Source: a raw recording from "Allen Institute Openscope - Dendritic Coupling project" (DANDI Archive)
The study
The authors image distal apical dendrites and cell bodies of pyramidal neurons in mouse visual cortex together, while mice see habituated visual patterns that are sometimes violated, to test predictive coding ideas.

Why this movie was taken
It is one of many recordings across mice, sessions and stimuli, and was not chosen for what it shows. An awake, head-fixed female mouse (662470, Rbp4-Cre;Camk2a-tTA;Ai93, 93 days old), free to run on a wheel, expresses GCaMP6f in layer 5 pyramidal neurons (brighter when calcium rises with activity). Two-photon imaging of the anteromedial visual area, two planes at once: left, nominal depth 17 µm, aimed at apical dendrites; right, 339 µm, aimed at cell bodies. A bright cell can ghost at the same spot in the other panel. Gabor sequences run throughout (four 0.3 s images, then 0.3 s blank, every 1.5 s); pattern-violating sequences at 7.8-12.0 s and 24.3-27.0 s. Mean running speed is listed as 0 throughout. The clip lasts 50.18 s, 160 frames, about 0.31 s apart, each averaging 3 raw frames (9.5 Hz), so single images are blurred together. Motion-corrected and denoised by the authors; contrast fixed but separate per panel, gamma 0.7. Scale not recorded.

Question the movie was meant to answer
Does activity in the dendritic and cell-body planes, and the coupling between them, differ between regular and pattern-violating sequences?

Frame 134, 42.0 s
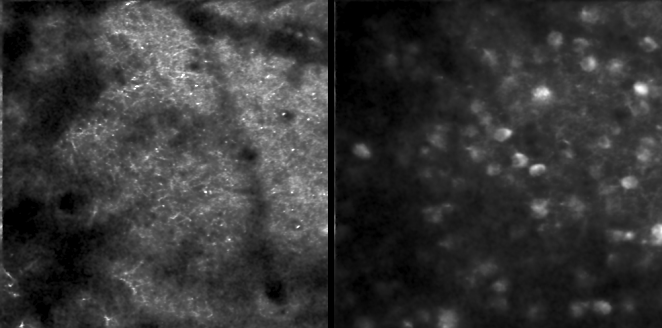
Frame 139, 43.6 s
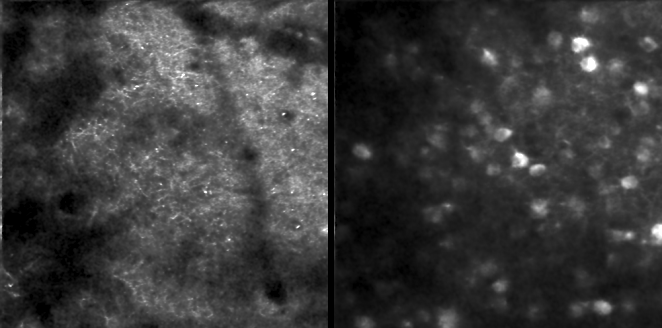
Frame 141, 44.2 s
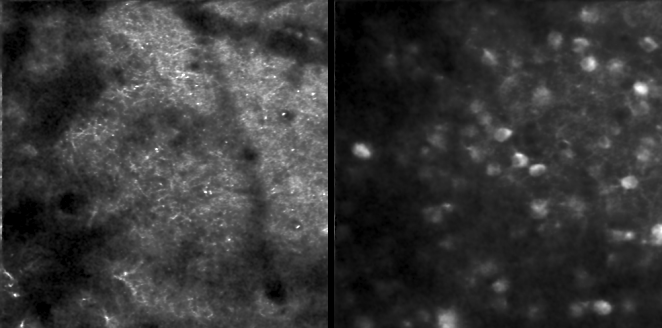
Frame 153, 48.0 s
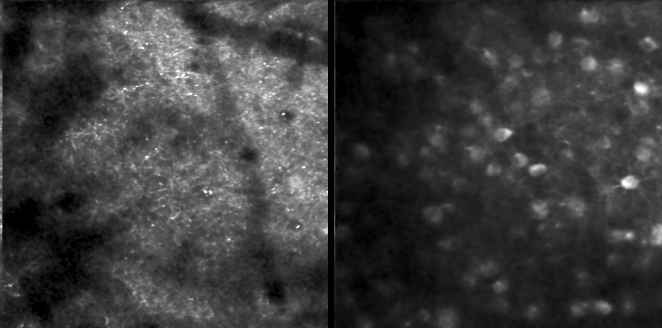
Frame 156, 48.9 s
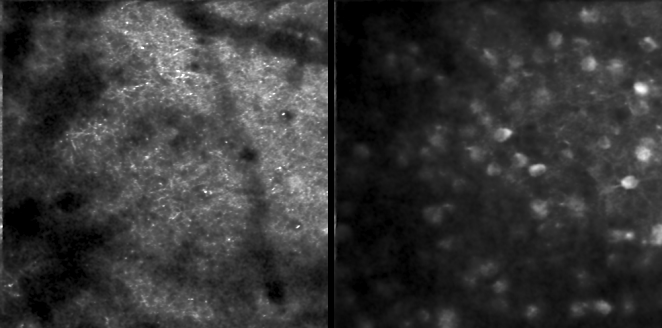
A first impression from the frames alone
One set of tuft branches and one lower-edge soma activate together at least four times within about 6 s. Seen: well-separated branches and the same soma are lit together at 42.0, 42.6, 44.2 and 48.3 s, and the branches fade faster than the soma each time. Most branches do not lie over the soma, so they are not its ghost. Inference: this is the best candidate in the movie for one neuron seen in both its tuft and its soma, joined by back-propagating spikes or dendritic calcium spikes. Common drive to several cells would look the same. If it is one cell, the event sizes give a direct measure of soma-tuft coupling under regular sequences.

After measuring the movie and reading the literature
One layer 5 neuron's tuft and soma co-fire
Six scattered dendrite segments near the brain surface and one cell body about 320 µm below (nominal depths) brighten in the same frames in four events of one clip, so they probably belong to one neuron, although not every segment joins every event and nobody has traced the connection.

Layer 5 pyramidal neurons send a dendritic tuft to the brain surface, and this dataset asks how tightly the tuft follows its soma. The first reader proposed that a few tuft branches and a soma cut by the lower edge are one cell. The tests that would settle it, tracing the trunk and comparing events over the full session, cannot be run on this clip. What can be measured favours it, at about 80%.

Six segments and the soma are nearly silent for 38 s, then share peak frames in 4 of 4 main events, at 39.4, 42.6, 44.2 and 48.3 s. The bout lasts 9 s, not 6 s. This soma is the best match of 74 deep-plane spots for all six segments, and no shift of the mean trace equals it (0 of 141). Within the bout alone it leads for only four of six. In the 44.2 s event the three left-edge segments fall to about 0.3 of peak in a frame while the soma stays at 0.63. Ghosting does not explain thin branches far from the soma, and there is no lateral motion.

In the same mouse five days later, the fork and left-edge segments fire together once, with the strip beside the expected soma position; the strip ranks first of 54 spots for four of five segments. This is weak support: 4.3% of shifts do as well, and the strip also brightens once nearly without the branches. An earlier session has no joint event and no soma in view.

Coupling is not uniform across branches. Of three large events, the y212 segment misses one (steps 153, 5, 119), the y299 segment another (140, 46, 2), and the upper arm of the fork is dark at 44.2 s. No other visible soma accounts for these segments, but one outside the field could, and small focus changes are not excluded.

The clip is an excerpt chosen for no feature, three raw frames averaged, denoised and shrunk. Averaging hides order and timing below 0.31 s, can merge separate spikes, and short excerpts with one bout inflate correlation. It does not create coincidence between separately stored planes. Denoising or axial movement could alter single-branch amplitudes.

The nearest known work traced V1 layer 5 neurons and found strongly correlated tufts coupled to the soma, with slower somatic kinetics (PMC6974354). This is another example of that, untraced. What would be new is branches missing large events, which I hold at 0.25. What is seen is coincidence and unequal participation in one candidate cell; cause, direction and any link to regular sequences are untested.

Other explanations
1. Several neurons under common drive, or two neurons sharing the six segments: about 17%. For: some segments miss some events (one shared time course explains 0.897 of the step sizes); for two segments the soma is not clearly best within the bout; four peaks fall at similar sequence phases (0.15, 0.31, 0.38, 1.49 of 1.5 s; Rayleigh R 0.81, n=4, post hoc). Against: no other visible soma matches; what is left of y212, y299 and the fork tip after removing the strong segments matches no spot better than shifted data (0.24, 0.29, 0.21 against null medians 0.31, 0.41, 0.29). A second soma outside the field cannot be excluded.
2. Cross-plane ghost: under 2%. Ghosts lie at the same spot; the branches do not overlap the soma.
3. Motion or focus: under 2% for the coincidence. A few-micrometre focus change could still alter single branches; texture correlation is a weak test of it.
4. Denoising: under 1% for coupling between planes, stored as separate files (inference); it could alter branch amplitudes.

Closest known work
Nearest: PMC6974354 (opened; Francioni 2019), V1 layer 5 neurons, soma, trunk and tuft imaged semi-simultaneously. Same: tuft branches highly correlated (r=0.92), nearly all tuft events seen in soma, about 40% of somatic events lost on the way to the tuft, slower somatic kinetics; 3% of transients branch-specific, limited to the smallest. Left as new: only one further, untraced example, in AM and in two planes imaged together; and segments that drop out of large events, if they belong to this cell. PMC6821494 (opened; Kerlin 2019): motor cortex, most dendritic transients coincide with global events, task signals compartmentalised by branching, examples of branch differences in L5 tufts. PMC8979587 (opened; Landau 2022): back-propagating spikes fail to raise calcium in some layer 2/3 branches but not in sisters; possible mechanism, not shown here. PMC11677229 and PMC13537764 (abstracts only): layer 5 tuft calcium spikes followed over days; tuft v soma in frontal cortex. Beaulieu-Laroche 2019: not opened, cited in checks.

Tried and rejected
Ghosting and lateral motion: rejected. Phase locking to the sequence: four chosen peaks, and the later-session event falls at another phase; not claimed. Neighbouring soma as owner: rejected in both movies. Second visible soma owning the weak segments: none found. Claim that the five-day repeat is the strongest evidence: withdrawn after the shift test (4.3%) and the frame-10 strip event. First cross-session traces failed through an erosion setting; rerun in a check.

